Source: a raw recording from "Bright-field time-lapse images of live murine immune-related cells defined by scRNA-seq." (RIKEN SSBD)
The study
The depositors filmed single live mouse cells in bright field, then isolated each with an automated cell picker and profiled it by single-cell RNA sequencing, which gave its type. One set covers three cell lines (T cell, leukemia, hematopoietic progenitor); the other covers primary peripheral blood mononuclear cells (CD4+ T, CD8+ T and B cells).

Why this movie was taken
It is one of many in the blood-cell set, pairing a cell's appearance over time with its sequenced type. It shows one primary CD4+ T cell; any other cell in view is of unknown type. No treatment, stimulus or control is recorded; medium, temperature and substrate are unknown. Nikon Ti2-E inverted microscope, 20x objective, one focal plane. Grey level is optical contrast and depends on focus; there is no fluorescent marker. 30 frames, 1 min apart, 0 to 29 min. The field is a 32 x 32 µm crop, enlarged 4x (bicubic) to 0.08 µm per pixel, so fine detail is limited; contrast is fixed and no frames were dropped or averaged. The crop appears to be re-centred on the cell in each frame (inferred), so travel cannot be read.

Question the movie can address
What do the cell's outline, size and internal texture look like over 29 min, and do they change?

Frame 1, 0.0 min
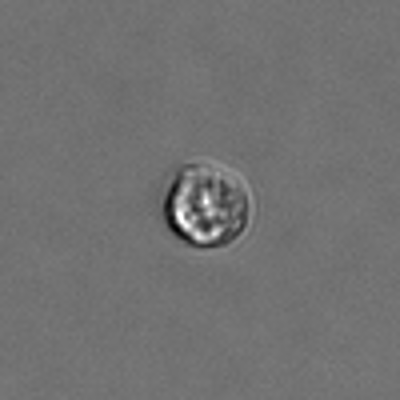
A circulating CD4+ T cell is a helper lymphocyte: it patrols blood and lymphoid tissue, and when its receptor meets matching peptide on MHC class II it directs other immune cells through cytokines. In a resting cell the nucleus, packed with clumped heterochromatin, fills most of the volume, leaving a thin rim of cytoplasm with a few mitochondria. Beneath the membrane, cortical actin and myosin, linked to the membrane by ERM proteins, keep the cell round; chemokine or antigen signals loosen that cortex so that the cell can polarise and crawl or spread. Here no stimulus is recorded, so the movie probes what the cell does on its own over half an hour before its transcriptome is read.

At the start the cell is rounded and unpolarised, about 7 µm across, the size expected of a small resting lymphocyte rather than an enlarged blast. Its edge is continuous, slightly flattened in places, with no leading lamella, uropod or obvious bleb, suggesting an intact membrane under cortical tension. The coarse mottling inside probably comes from chromatin clumps and overlying organelles, but without a label and in one focal plane they cannot be told apart. No neighbour touches it, so contact signals from another cell are not evident.

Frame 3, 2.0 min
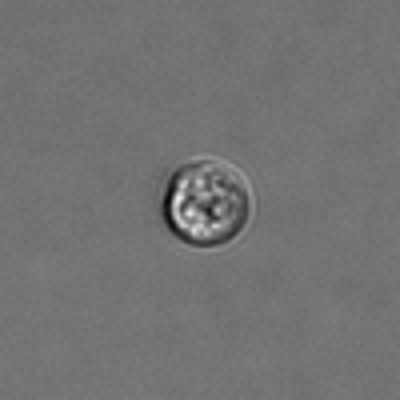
The T cell stays round and unpolarised at about 7 µm, with no swelling or spreading, yet it is not staying in place. It travels about 16 µm in two minutes, judged from faint background shading that is fixed in the optics and slides past it. Naive T cells that crawl or swim in response to chemokine first polarise [PMC10562802], so a round cell moving like this is more probably being carried or rolled along the dish bottom; drift of the dish itself cannot be excluded.

Its interior changes as well: the coarse mottling takes on a new pattern at 1 min and another by 2 min, with no feature that can be followed confidently. Chromatin sites tracked in a human cell line wander through only about 0.7 µm² in an hour [PMC3961414], so wholesale chromatin remodelling is an unlikely cause. More probably the whole cell turns as it travels, bringing different chromatin and organelles into the focal plane; organelle movement or a small focus shift could contribute.

The flattened stretches of the edge have largely smoothed out, either because the actomyosin cortex is rounding up or because a turning cell presents a different profile; two minutes cannot separate these.

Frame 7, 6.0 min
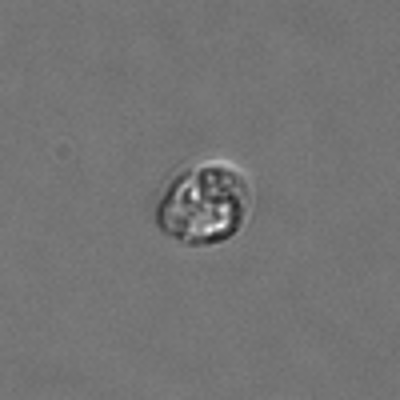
The T cell abruptly loses its round shape, probably because its actomyosin cortex has begun contracting unevenly. Through 5 min it stays round to slightly oval while its interior keeps changing pattern. Within the next minute the outline becomes angular and lobed: notches indent opposite sides, and a dark fold curves inward, setting off a mottled lobe from the main body. Overall width remains about 7 to 8 µm, so redistribution of existing volume is more likely than growth. Turning may still contribute, but a rigid sphere turning would not produce these indentations.

In migrating lymphocytes, RhoA-driven myosin contraction squeezes cytoplasm and the deformable nucleus, while weakened ERM links let the membrane bulge. The smoother, less granular lobe beyond the lower notch could be such an organelle-poor protrusion, perhaps an early step towards polarity. One frame cannot establish a front and rear, and early apoptotic blebbing remains possible, although the cell has not visibly shrunk or fragmented.

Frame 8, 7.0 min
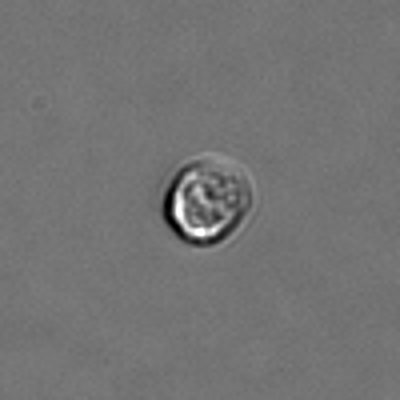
The T cell recovers a nearly round outline within a minute, so the deformation was reversible and its cortex can apparently regain even tension. Both notches and the inward fold are gone, and the smooth lobe beyond the lower notch has merged into the body, so that lobe was not a lasting front or rear. The cell is still about 7 to 7.5 µm across, without visible shrinkage or fragmentation. This makes progressive apoptosis less likely, although individual apoptotic blebs can also retract.

The cell is not fully symmetric. One side has a strong, steep rim, while the opposite, upper right side carries a smooth, weak-edged cap beyond the mottled interior. The cap is a poor candidate for an actin-rich leading protrusion, because the cell moves about 4 µm in this minute with the cap at its trailing side and its strong rim toward the front. A shallow, organelle-poor bulge is possible. So is a tilted cell, and the rim has been strong on the same side in most frames while the interior changed, which points to slightly oblique illumination. Travel at this speed with no lasting front fits a cell being carried better than one crawling.

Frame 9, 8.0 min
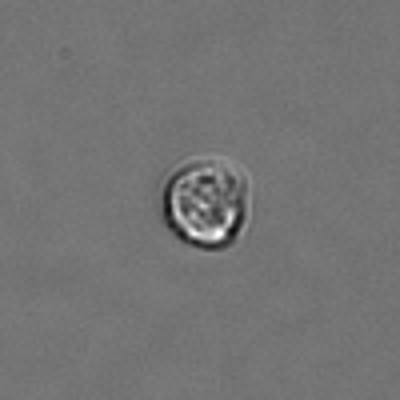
The T cell keeps the rounded shape it regained a minute ago, and the smooth cap has largely been lost. Mottled material now reaches almost to the edge where the cap had been, leaving only a narrow, weakly defined margin on the upper right shoulder, and the strong rim runs more evenly around the rest of the cell. A stable leading protrusion would be expected to persist or extend, so this weakens the earlier guess of polarity. Either the cortex drew a short-lived, organelle-poor bulge back in, or a tilted cell turned to present a different profile.

The interior has again changed pattern beyond feature-by-feature tracking, which favours turning, though organelles flowing back into a retracting bulge would also fill the cap. The cell remains about 7 to 7.5 µm across, with a continuous edge and no fragments, so the brief deformation at 6 min has so far led to neither sustained crawling shape nor visible cell death.

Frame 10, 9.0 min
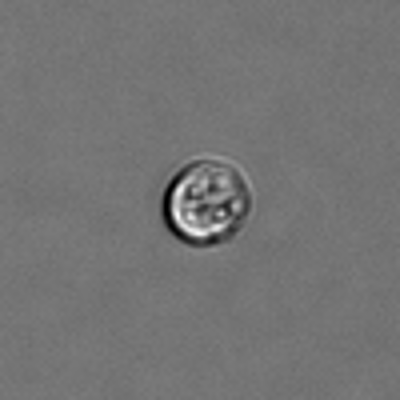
The T cell settles further into its rounded state, suggesting that cortical tension is holding after the deformation at 6 min. The flattened right flank and the irregular upper right shoulder have filled out into a smoother, nearly circular outline, still about 7 µm across, with no lamella, tail or detached fragment.

The interior now resolves into fewer, coarser patches separated by paler bands. Mouse lymphocyte nuclei carry prominent chromocentres, clusters of pericentromeric heterochromatin, and some patches could be these; mitochondria or vesicles over the nucleus could look similar. Apoptotic condensation could also coarsen chromatin, but the cell has not shrunk and one frame is not a trend, so turning or a change of focal level is likelier.

The strong lower right rim has weakened, leaving a smooth, narrow margin along the right side. Such a shifting weak edge fits a rolling or tilting cell better than a fixed leading edge, though local cortical remodelling remains possible.

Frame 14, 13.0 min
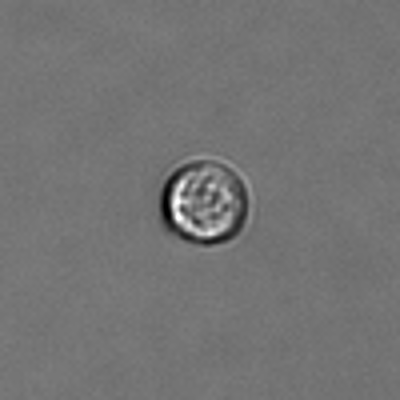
The T cell stays round at about 7 µm but briefly shows a narrow crescent or shallow cap along its right flank, lost within a minute or two. At 11 min that margin is pale and broken; by 12 min a curved inner boundary separates a narrow crescent from the mottled body; by 13 min the mottling again fills a nearly circular outline. The boundary may be the edge of an off-centre nucleus, or the neck of a low bleb whose cortex reassembled and pulled it back. The cell is still travelling, about 15 µm over these four minutes, so turning or tilting could also reveal and hide it.

The pale margin itself is probably not a property of the cortex. The left or lower left rim has been the strongest in nearly every frame so far, although the interior pattern has changed each minute; a marked side of a turning cell would have moved round with it. Slightly oblique illumination explains this better than a preferred weak side, while the crescent and its inner boundary remain real but brief features.

The coarse patches of 9 min have given way to finer mottling, so progressive apoptotic chromatin condensation finds no support.

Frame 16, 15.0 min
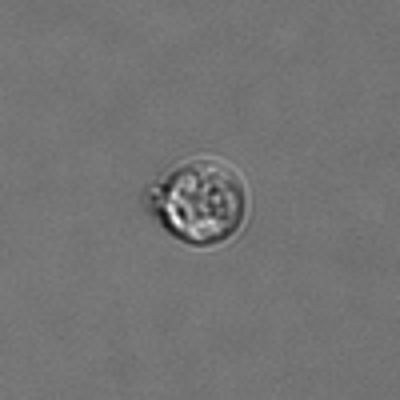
The T cell has almost stopped travelling, moving only about 1.5 µm in two minutes after several micrometres a minute earlier, and during this pause it grows or reveals a small, granular knob. The knob sits on its left flank, is roughly 1 µm long and was absent a minute earlier. A bleb or tuft of membrane could form this quickly. One possibility is that the membrane has caught on the substrate, holding the cell and drawing out a tether, but nothing here reports adhesion. An attached platelet or vesicle turned into view would look similar.

The knob is a doubtful uropod. It lies to the side of the cell's earlier path rather than behind it, and there is no opposing lamella; the pale upper right margin roughly opposite recurs in most frames and is probably an illumination effect.

The interior still changes while the cell is nearly stationary, becoming coarser with a dark spot near the left edge. Rolling along the dish therefore cannot be the whole cause of its turnover; spinning in place, organelle movement or a focus shift must contribute. The body remains about 7 µm across, so early apoptotic blebbing is possible but not supported by shrinkage.

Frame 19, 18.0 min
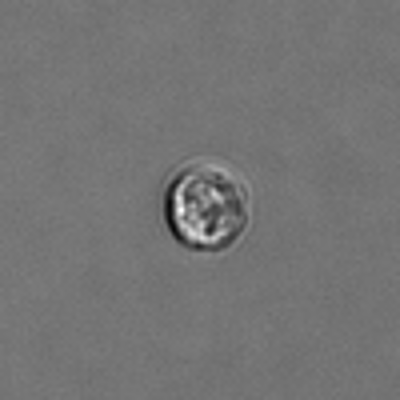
The T cell loses the left-flank knob within a minute without leaving a tail, which argues against a uropod. By 16 min only a slight thickening marks the site, with no fragment beside it. A small bleb whose cortex reassembled and drew it back would fit, since blebs in other cells retract over one to two minutes [PMC4632591], but a knob turned out of view or a shed vesicle would look much the same. The cell then moves on in fits, about 1.5, 4.5 and 1.5 µm in successive minutes. If the knob was a tether, its loss may have freed the cell, but the match in time is all that suggests it.

The opposite flank stays changeable. A narrow crescent lies along it at 17 min, and by 18 min there is a small pale bulge above a blunt corner, probably a local cortical bulge or ruffle. The interior changes pattern every minute while the weak rim keeps to this side; in a turning cell that points mainly to uneven illumination, although the bulge itself looks like a real shape change. The body stays near 7 µm and intact, so progressive apoptosis remains unsupported.

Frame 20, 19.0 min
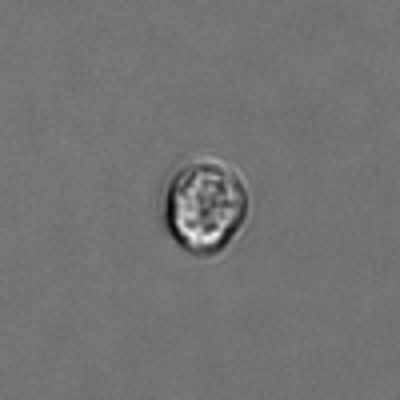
The T cell draws in or turns away the pale bulge on its right flank within a minute and becomes slightly egg-shaped, about 6.5 by 7.3 µm, narrowing toward its lower end. The lower right flank has straightened and the blunt corner above it has become a rounded shoulder. A modest, uneven contraction of the actomyosin cortex could squeeze the cell this way while roughly conserving volume. A slightly non-spherical cell turning to a new profile would look similar, and the interior pattern has again changed too much to follow.

The narrow end is an unlikely uropod. The cell moves nearly 5 µm in this minute, and the taper points forward along its path, whereas a uropod trails; no lamella lies at either end, and earlier asymmetries faded within minutes. The lower right rim has strengthened along the straightened flank, so local shape or tilt changes the edge contrast, but the left rim is still about twice as strong as the right, as expected if uneven illumination adds a constant bias. The membrane edge remains intact, without fragments.

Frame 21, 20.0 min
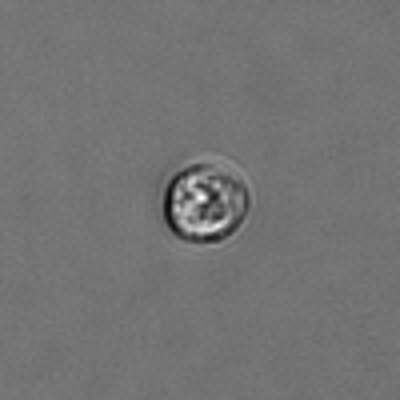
The T cell loses its taper within a minute and rounds up to about 6.8 by 6.5 µm, so the narrowed lower end was not a lasting uropod. The lower pole has become broad and evenly curved, as expected if an uneven contraction of the actomyosin cortex relaxed and tension rounded the cell again. Turning a slightly elongated cell toward its long axis would give the same profile, and the small difference in outline is not good evidence of volume loss.

The upper right shoulder again has a pale, weakly defined margin, while a narrow, smooth crescent separates the mottled body from the right rim. This could be organelle-poor cytoplasm beside an off-centre nucleus or a shallow cortical bulge, although tilt remains possible. The interior now shows a bright central spot flanked by dark patches, probably organelles or chromatin brought into a new focal relationship. Its edge remains unfragmented, so recurrent, reversible shape change still fits better than stable polarity or progressive apoptosis.

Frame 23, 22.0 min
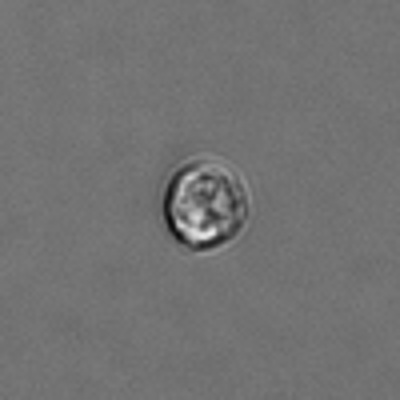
The T cell rounds up and then draws out again within a minute, either because its cortex alternates between even and uneven tension or because a slightly elongated cell is turning. At 21 min it is almost circular, about 7 µm across, with a nearly continuous rim; by 22 min it is about 6.8 by 7.3 µm, its lower left flank has straightened, and its lower pole forms a blunt point.

This resembles the taper at 19 min, but the repeat is weak evidence for a contractile pole or a start of polarity. In this minute the cell moves between 7 and 8 µm, one of its faster steps, with the blunt point facing forward, and in other T cells a contractile uropod trails. The weak upper and upper right margin opposite the point has been pale in most frames and probably owes more to illumination than to a front. Brief drag where the cell touches the dish could also deform it, though contact cannot be seen here.

Along the right side, a dark inner band sets off a narrow crescent, possibly the edge of the nucleus or a shallow membrane fold. The outline is intact and unshrunken, so apoptosis remains unsupported.

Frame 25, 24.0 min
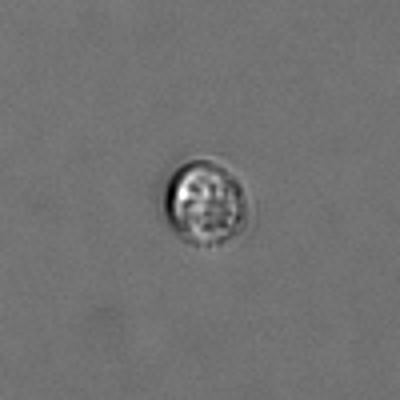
The T cell loses the blunt lower point within a minute, again leaving no lasting tail, while it keeps moving about 5 µm a minute. At 23 min its lower left side is a flattened base meeting a rounded lower right bulge; by 24 min both have given way to a rounder lower pole. Cortical contraction may have shifted and then relaxed, or the cell may have turned as it travelled.

The weak margin has also spread. By 24 min the left and upper left rim is strong, the upper right is pale as before, and the lower pole and lower right flank have become faint and beaded. A steady illumination bias cannot produce that new faintness, so part of the edge has probably tilted or rolled out of focus, which would also explain the interior's change from winding bands at 23 min to finer mottling. The beads could be microvilli, small ruffles or peripheral organelles, though at this size they may be an image-processing effect. The cell remains about 6.5 by 7 µm, without fragments, so progressive apoptosis is still unsupported.

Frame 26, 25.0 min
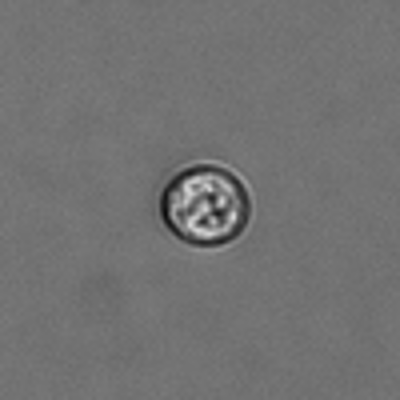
The T cell probably shifts in height or tilt relative to the focal plane, because a strong rim now encloses it on every side, including the lower pole and lower right flank that were faint and beaded a minute ago. Rim strength depends on focus and does not report cortical tension, so the even rim is not evidence that tension has evened out, although a rounding cortex that drew in ruffles could contribute. The beads therefore cannot be treated as lasting microvilli or blebs.

The outline is about 7.3 by 6.8 µm, with its longer axis now across the cell rather than top to bottom, and a slight flattening remains at the lower left. This swap with little change in area fits turning or a small reversal of contraction, not swelling. The cell also slows, to less than 3 µm in this minute.

The interior has become coarse, with dark patches right of centre and a narrow grey zone inside the left rim, perhaps cytoplasm beside an off-centre nucleus. As such coarsening was reversible earlier, and the edge is intact, apoptosis remains unsupported.

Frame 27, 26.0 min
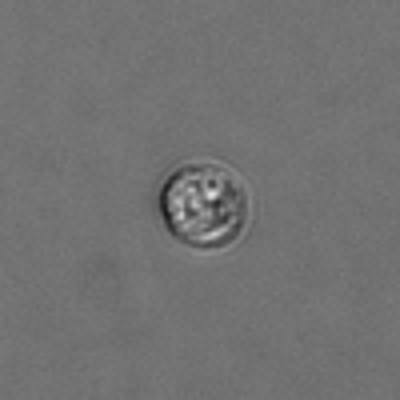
The T cell keeps its outline, still nearly circular at about 7 µm, while its rim becomes uneven again: strong on the left, faint around the upper right and right. Because the rim changed without a matching change in shape, tilting or a focus shift is again the likeliest cause. The cell is moving slowly, less than 2 µm in this minute, so it may be turning almost in place.

Two internal features emerge within this minute. A bright band lies just inside the lower right margin, setting off a smooth grey crescent. It may trace the edge of an off-centre nucleus beside organelle-poor cytoplasm, or a shallow membrane fold. Near the upper right, a ring about 1 µm across surrounds a dark centre, probably a vesicle, vacuole or lipid droplet, though a dense granule or surface particle out of focus would give the same ring. One frame cannot show whether it formed or rotated into view.

The cell has not shrunk or fragmented, so neither feature is good evidence of apoptosis.

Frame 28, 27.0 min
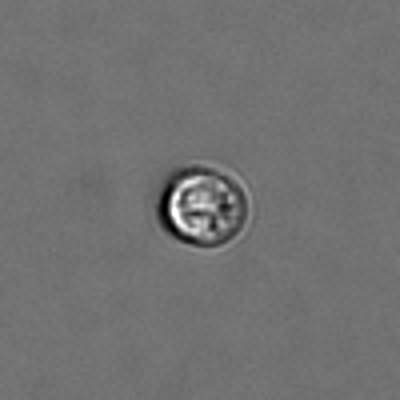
The T cell stays rounded and intact, about 7.1 by 6.5 µm, but neither internal feature of 26 min persists. The small ring near the upper right and the band setting off the lower right crescent are gone, so a vacuole or lasting cytoplasmic crescent gains no support; the ring's source may have turned or moved out of focus rather than dissolved.

A strong rim again surrounds the cell, thickest on the left, where a bright arc lies just inside it. Because the rim and arc strengthened together with little change in outline, the cell probably tilted or shifted in height, and the arc may be refraction at its curved edge. This also weakens my reading of the 26 min band as a nuclear boundary.

A dark, slightly curved band now crosses the interior, with dark patches to its right. A nuclear fold, chromatin clumps or overlying organelles could produce these. The coarsening lacks the shrinkage or fragmentation that would make apoptosis likely.

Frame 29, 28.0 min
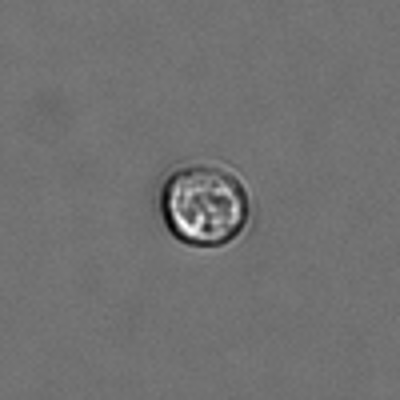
The T cell holds its rounded shape, about 6.9 by 6.4 µm, while its interior is again rearranged, so its cortex is probably under fairly even tension as the cell turns or tilts. The dark band that crossed the interior at 27 min is gone, replaced by scattered patches and a dark spot near the lower pole. A lasting nuclear fold therefore gains no support; chromatin clumps or organelles passing through the focal plane explain such quick turnover better.

The bright arc inside the left rim has shrunk toward the lower left and a fainter one has appeared on the right, while the heavy left rim has thinned. This supports refraction at a tilting, curved edge over a fixed internal structure. The upper margin is now weak, with a grey, finely mottled zone beneath it, possibly cytoplasm beside an off-centre nucleus. No lamella, tail or fragment accompanies it, so neither polarity nor apoptosis gains support.

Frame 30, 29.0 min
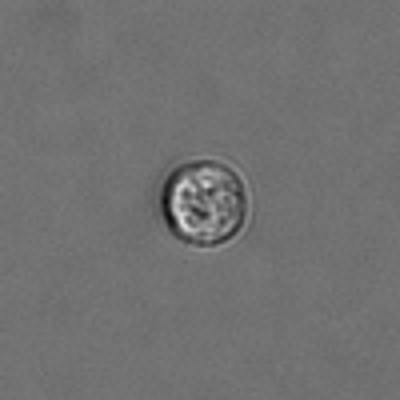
The T cell ends the half hour as it began, rounded, intact and unpolarised, but some 125 µm from where it started. It moved about 7 µm in this last minute and averaged 4.6 µm a minute, almost in a straight line, with a slowdown around 14 to 16 min. A chemokine-responsive naive T cell of that speed would be expected to polarise [PMC10562802], so this one was probably carried or rolled rather than crawling. Its outline has gone from slightly flattened to almost circular, about 6.8 by 6.9 µm, so its cortex is probably still under fairly even tension.

The interior has turned over again: the dark spot near the lower pole is gone, and finer mottling surrounds a short oblique dark bar left of centre, probably chromatin or organelles brought into focus as the cell turns or tilts. The bright arc has spread back up inside the left rim, while the right margin is thin and grey. Because this left-right contrast keeps returning while the interior changes, uneven illumination probably adds to the tilt I favoured at 28 min.

Over 29 min the cell shows brief, reversible deformations but no net growth, spreading, lasting tail or fragmentation. That is compatible with a viable resting lymphocyte, though shape alone proves neither viability nor quiescence.

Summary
A resting CD4+ T cell stays round because actomyosin, linked to the membrane by ERM proteins, keeps its cortex under tension around a large, heterochromatin-rich nucleus. From 0 to 5 min the cell was round to slightly oval and unpolarised, about 7 µm across. At 6 min it became notched and lobed, then recovered by 7 min, probably through a brief uneven contraction. Smaller asymmetries followed: a smooth crescent at 12 min, a left-flank knob at 15 min, a pale bulge at 18 min, and tapers at 19 and 22 min. Each faded within a minute or two, so none became a lasting front or uropod. Meanwhile the cell travelled about 125 µm relative to the imaging field, almost in a straight line at a mean of 4.6 µm a minute, nearly pausing from 13 to 15 min. It stayed mostly round throughout, so it was probably carried or rolled rather than crawling. From 25 to 29 min it stayed nearly round while its rim contrast and interior kept changing, probably because it turned, tilted or shifted in focus. It never visibly spread, grew or fragmented, which is compatible with a viable resting lymphocyte but does not prove viability or quiescence.

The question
The movie answers this partly. Outline and size are fairly clear: the cell is rounded and about 7 µm across at 0, 8, 25 and 29 min, with temporary departures at 6 min (lobed), 15 min (knob), and 19 and 22 min (tapered). Apparent size shows no lasting trend, although one focal plane gives a profile and not volume. The internal texture plainly changes, from coarse patches at 9 and 25 min to finer mottling at 13 and 29 min. The movie cannot say whether chromatin or organelles rearranged or the cell merely turned, tilted or changed focal level. The weak upper right rim is mostly not a cell feature: the left side stayed strongest in 29 of 30 frames while the interior turned over, so oblique illumination is the likelier cause. One cell without a control cannot show what is typical of CD4+ T cells.

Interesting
1. The cell travelled far while staying round. In other recordings of this set a CD4+, a CD8+ and a B cell drift in nearly the same direction at about 6 to 7 µm a minute, another CD4+ cell does so only from about 4 to 14 min, and a CD4+ cell from this plate stays put. A shared direction across cell types suggests medium flow or a sloping dish, with only some cells held down. I am confident of the displacement, moderately of passive drift; dish movement is not excluded. Inert beads filmed beside the cells, with and without an adhesive coating, would test it.

2. The cell deformed strongly at 6 min and recovered within a minute. This could be a spontaneous myosin-driven contraction with a retracting bleb. I am confident of the shape change, much less of its cause. The tapers at 19 and 22 min are weak evidence of polarity, since both pointed forward along the path, where a uropod would trail. The knob at 15 min coincided with the pause in travel and might have been a membrane tether, at low confidence. Imaging F-actin, myosin and ERM proteins every few seconds, with and without blebbistatin or a ROCK inhibitor, and contact with the dish by interference reflection, would test these.

3. The interior pattern changed almost every minute under a mostly round outline, and on average it persisted less than in the stationary cell from the same plate. Whole-cell turning is therefore moderately likely. Turnover continued while travel paused, so rolling is not the whole explanation; spinning in place, nuclear rotation, organelle movement or focus changes are possible. Z-stacks with DNA and mitochondrial dyes and sparse surface beads would separate these, and gentle tethering should slow the turnover if the whole cell turns.

